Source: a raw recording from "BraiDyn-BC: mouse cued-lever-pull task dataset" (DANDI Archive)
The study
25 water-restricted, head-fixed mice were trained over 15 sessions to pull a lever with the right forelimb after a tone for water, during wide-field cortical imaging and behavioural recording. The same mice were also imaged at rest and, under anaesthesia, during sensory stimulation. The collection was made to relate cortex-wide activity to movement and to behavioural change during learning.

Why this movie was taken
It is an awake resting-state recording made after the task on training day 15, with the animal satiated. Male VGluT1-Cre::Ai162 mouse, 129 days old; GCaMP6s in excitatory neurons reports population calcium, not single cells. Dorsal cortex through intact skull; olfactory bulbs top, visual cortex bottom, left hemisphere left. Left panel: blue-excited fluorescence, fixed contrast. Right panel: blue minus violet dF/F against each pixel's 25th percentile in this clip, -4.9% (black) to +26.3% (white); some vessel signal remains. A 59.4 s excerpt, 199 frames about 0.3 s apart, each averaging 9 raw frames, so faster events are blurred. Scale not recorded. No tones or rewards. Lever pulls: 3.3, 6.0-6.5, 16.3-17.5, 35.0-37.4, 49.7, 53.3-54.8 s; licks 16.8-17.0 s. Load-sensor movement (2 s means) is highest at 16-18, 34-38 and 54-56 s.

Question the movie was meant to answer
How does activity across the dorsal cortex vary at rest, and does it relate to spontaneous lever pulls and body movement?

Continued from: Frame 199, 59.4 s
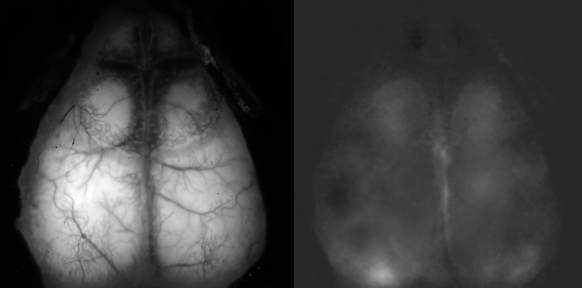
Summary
The dorsal cortex of this resting mouse behaves as coupled regional networks. Thalamic input, callosal connections and arousal normally align the hemispheres, and GCaMP6s reports pooled excitatory calcium with some carry-over between frames. Lateral somatosensory cortex was active at 0.0 s, before any pull, and bilaterally again at 10.2-10.8 s without one. Parietal, probably limb and trunk, populations rose bilaterally around the three bouts of pulling (15.3-18.0, 35.4-38.1 and 53.7-57.0 s), reaching about 19-21%, and more weakly around the pulls at 3.3, 6.0-6.5 and 49.7 s. Activity withdrew afterwards, leaving frontal and left lateral cortex low and posterior cortex active at 18.9 s.

Between pulls, the network alternated between territories: a visual surge at 24.0 s, a sensorimotor collapse by 25.5 s, then frontal against low parietal cortex at 29.7-31.5 s. Visual cortex surged again at 31.8, 33.3 and 34.2 s while medial parietal cortex stayed low. Visual activity became lopsided at 43.8-48.9 s. By 59.4 s weak frontal activity and a left posterior focus remained. The sinus signal probably reflects blood or brain movement.

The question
The movie answers partly. Resting activity varies strongly by region, usually bilaterally, from somatosensory activity (0.0 s) to visual surges with low sensorimotor cortex (33.3 s) and weak patchiness (59.4 s). Broad parietal activity accompanies pulling and strong body movement most clearly at 16.8-17.7, 35.7-37.8 and 54.3-56.7 s; about 14-15% of each peak is present before blood correction. Across 2 s means it follows load-sensor movement (r about 0.7), but mainly through those three bouts (rank correlation 0.3-0.4). Its symmetry fits body feedback and arousal better than a right-forelimb command. Anterolateral frontal activity led the 35.0 and 53.3 s pulls but not the others, and occurred without a pull at 30.0-31.5 s. The relation is loose: the largest visual surges occur without pulls, and parietal cortex before pulls was raised (16.3 s), suppressed (35.0 s) or recovering (53.3 s). Six pulling episodes and imperfect blood correction cannot establish cause.

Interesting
1. Visual cortex surged at 24.0, 31.8, 33.3 and 34.2 s, halving within about 0.3-0.6 s, with medial parietal cortex low. Similar surges occur in two task recordings of this mouse and in another resting mouse. They could be a shared thalamocortical state or eye-related input. Brief bilateral events in some GCaMP6 lines are epileptiform, though usually anterolateral (PMC5604087). I am confident that they are calcium events: they appear before blood correction, and image shift is too small to make them. Test with eye and pupil video, darkness, and cortical and thalamic recording.

2. Sensorimotor suppression moved from front to back after several pulls (18.0-19.5, 50.7-51.9, 57.0-57.6 s), with frontal rebound after the last two, and also followed visual surges. It could mark fading arousal and feedback. Confidence is moderate for the sequence and low for depth, because parietal fluorescence before blood correction was near baseline at 31.5 and 52.5 s, although it fell by over 4% at 25.5 s. Test by aligning many movement offsets, with electrophysiology and independent haemodynamic measurement.

3. A left posterior visual focus outlasted its right counterpart at 21.3-22.2, 46.8-51.9 and 56.7-59.4 s, although the right led at 16.8-18.3 and 55.5 s. The left also peaks higher in two earlier recordings of this mouse, so stable anatomy or optics may contribute alongside unequal visual input. Confidence is moderate for the asymmetry, low for its cause. Test with retinotopic mapping and covering each eye.

